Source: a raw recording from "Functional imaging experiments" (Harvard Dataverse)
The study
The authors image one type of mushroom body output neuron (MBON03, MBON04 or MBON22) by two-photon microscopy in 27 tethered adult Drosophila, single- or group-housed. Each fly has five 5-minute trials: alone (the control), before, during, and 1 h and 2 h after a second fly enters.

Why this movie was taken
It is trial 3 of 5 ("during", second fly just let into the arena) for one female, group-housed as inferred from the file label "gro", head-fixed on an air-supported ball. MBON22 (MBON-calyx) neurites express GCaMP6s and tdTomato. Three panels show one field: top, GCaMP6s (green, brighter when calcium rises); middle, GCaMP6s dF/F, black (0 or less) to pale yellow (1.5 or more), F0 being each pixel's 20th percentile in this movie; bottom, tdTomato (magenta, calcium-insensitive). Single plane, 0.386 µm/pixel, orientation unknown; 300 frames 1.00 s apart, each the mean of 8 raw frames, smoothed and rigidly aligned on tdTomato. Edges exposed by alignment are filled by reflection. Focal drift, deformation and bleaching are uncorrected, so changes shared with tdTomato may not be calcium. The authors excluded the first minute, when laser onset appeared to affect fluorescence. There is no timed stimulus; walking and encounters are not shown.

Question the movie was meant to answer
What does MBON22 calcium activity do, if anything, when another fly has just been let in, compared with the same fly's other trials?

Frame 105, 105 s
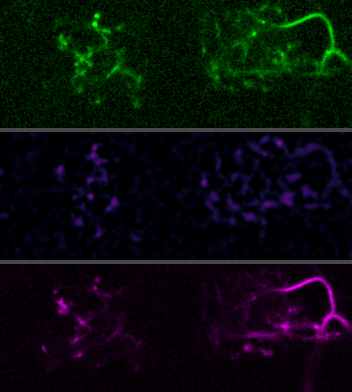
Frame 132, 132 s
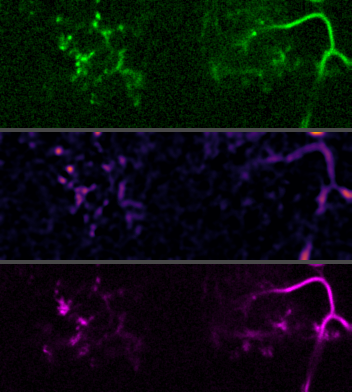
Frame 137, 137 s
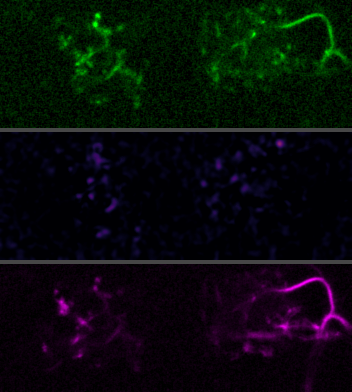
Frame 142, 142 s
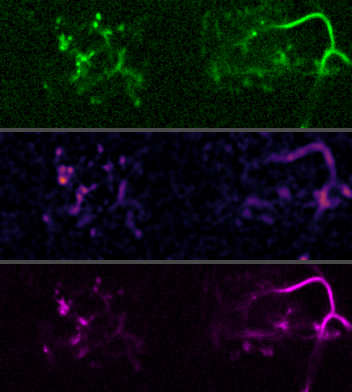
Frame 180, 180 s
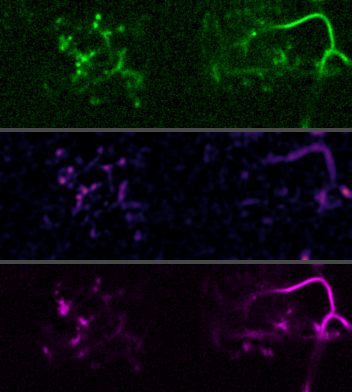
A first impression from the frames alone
The brain returns to the same displaced position roughly every 16-24 s, most regularly from about 183 s. The same fan branches, including one spot beside the top of the arch, come back in both reporters near 105-114, 183, 196-204, 219, 239-241, 259, 274-278 (partial) and 295-299 s. Weaker visits occur near 129-137 and 161 s. From 183 s the spacing is close to 20 s, and each visit is held for one to several seconds and then released. The notes treat these as irregular body movement. A near-regular return to one position suggests a repeating internal or motor programme. Established knowledge: adult flies show periodic heartbeat reversal as well as gut, crop, abdominal and proboscis movements, any of which could shift the brain. Which one acts here is a guess, and the regularity is judged by eye from sampled frames.

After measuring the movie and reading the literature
Fly brain shifts repeatedly, sometimes in regular rhythm
In one head-fixed fly the imaged brain tissue moved seven times to nearly the same second position in the last two minutes of this recording, about 19 seconds apart, and an hour later it moved to the opposite side about every 8 seconds, so much of the changing brightness is tissue movement and not nerve activity; what moved it was not seen.

What was not tested comes first: no video of the body was available, so the cause of the movement is inferred, and everything here is one fly. The 20 s rhythm also fails some tests, given below.

The brain does return to nearly one displaced position. In 7 of 7 late visits (183-299 s) the change from rest matches the other visits at r = 0.95-0.99, although the first is shallow and the sixth goes further. The long visit at frame 110 matches too; most smaller early ones do not clearly. tdTomato and GCaMP share the change (r = 0.98), so it is not mainly calcium. Local in-plane shifts cannot restore the resting picture (0.81-0.90 against 0.97-0.99): new neurites enter focus, so the tissue moves largely in depth, with some in-plane shift.

Timing is the uncertain part. The seven visits are 17, 19, 21, 19, 20 and 19 s apart. Surrogate traces rarely match this (p about 0.001-0.005), but shuffling the movie's own intervals gives 0.017-0.047, and windowed autocorrelation gives 0.09-0.15 in tdTomato and 0.39 in GCaMP. Before 180 s no rhythm was found. I give the 20 s period even odds.

Among the four other trials, 'before' reaches the same position and has a looser run of even spacing (22-29 s, p = 0.018 uncorrected). One trial, an hour later, has a plain rhythm: 36 pulses, 32 of 35 intervals at 6-11 s, autocorrelation 0.41 with no surrogate as high in 2000. There 34 of 36 pulses lie nearer the opposite side than rest. Failure to find rhythms elsewhere says little, as power was low.

A movement of the animal is the likeliest cause (about 80%, inferred): pulses are brief, and tempo and direction change between trials. Which organ is unknown; an instrument disturbance is not excluded.

Could processing have made it? Rigid alignment cannot bring new neurites into a single plane, reflection fill affects edges only, the PC and template choices were checked leaving visits out, and frames were not duplicated. Averaging 8 raw frames limits timing to about 1 s, making intervals look slightly more or less even, and could alias a motion near 8 Hz; raw frames were not available to test this.

Nearest opened paper: PMC8846588, which glues the proboscis against muscle-driven head motion. What is left as new is the rhythm in this one fly. The source paper was not found. The practical point is that dF/F in these five movies carries a movement signal and needs checking against tdTomato.

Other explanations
1. Chance run of irregular movements (about 50% for the 20 s claim). For: six intervals, found after looking; windowed autocorrelation p = 0.09-0.15 (tdTomato) and 0.39 (GCaMP); shuffled-interval p only 0.017-0.047. Against: CV 0.07, surrogate p about 0.001-0.005.
2. Heartbeat reversal (about 15%). For: insect hearts reverse periodically. Against: the one quantified case read, a mosquito, has bouts of 3.96 and 2.30 s, well short of 20 s though a cycle is near 6 s. No adult Drosophila period found. Untested.
3. Walking or posture bouts (about 20%, overlapping with animal origin). For: fly on a ball. Against: only 1.3 um mean motion in walking flies in another preparation. Untested here.
4. Microscope, stage, perfusion or air-supply disturbance (about 15-20%). For: whole field, rhythmic in one trial. Against: tempo and direction differ between trials. The trials with no detected period cannot exclude it (power 8-68%).
5. Calcium event (<3%). Against: carried by tdTomato, with different branches in focus.
6. Alignment or averaging (<3% for displacement). See full report.

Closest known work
NEAREST: PMC8846588 (passages read): head-fixed adult flies, proboscis glued 'to minimize head motion caused by muscle contractions'; 1.3 um mean motion on the ball. Same: muscle-driven head motion is recognised. Left as new: one fly in which displacement is rhythmic at 8 s in one trial, possibly near 20 s in part of another, on opposite sides of the rest plane.
PMC6197219 (passages read): nerve cord 'moves and deforms' during behaviour, registered on tdTomato. Differs: nerve cord, no period in the passages read.
PMC9411199 (passages read): large translations and non-affine deformations in cervical connective recordings. Differs: not brain, no period in the passages read.
PMC2944847 (passages read): mosquito heart reversals (3.96 s / 2.30 s) with abdominal contraction bursts (2.83 s). Same: seconds-scale internal rhythm. Differs: species, no brain displacement.
PMC5440168 (passage read): proboscis waxed for electrophysiology. PMC12214772 (passages read): motion confounds fluorescence, freely moving larva. PMC8623483 (opened): no match for reversal terms.

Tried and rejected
Edge-reflection recovery of rigid shifts failed. Periodogram peak against AR(1) noise not significant in the main movie (p = 0.11-0.96). Whole-movie rhythm not detected, at low power. The interval-evenness test does not find the visible 8 s rhythm in after-1h (CV 0.25-0.29, p = 0.49), since its 6 s merge joins neighbouring pulses, so its negatives for fast rhythms do not count. The autocorrelation test does find it. Injected 19.5 s pulses gave median windowed autocorrelation 0.51, but the full-trace test has only 8-25% power for 19.5 s. A single period shared by all trials is not seen. GCaMP/tdTomato in displaced relative to rest frames: arch 0.71 vs 0.66, left 0.83 vs 0.70, fan 1.14 vs 0.94: GCaMP is relatively higher in all three; different neurites are in focus, so a small calcium component is neither shown nor excluded.

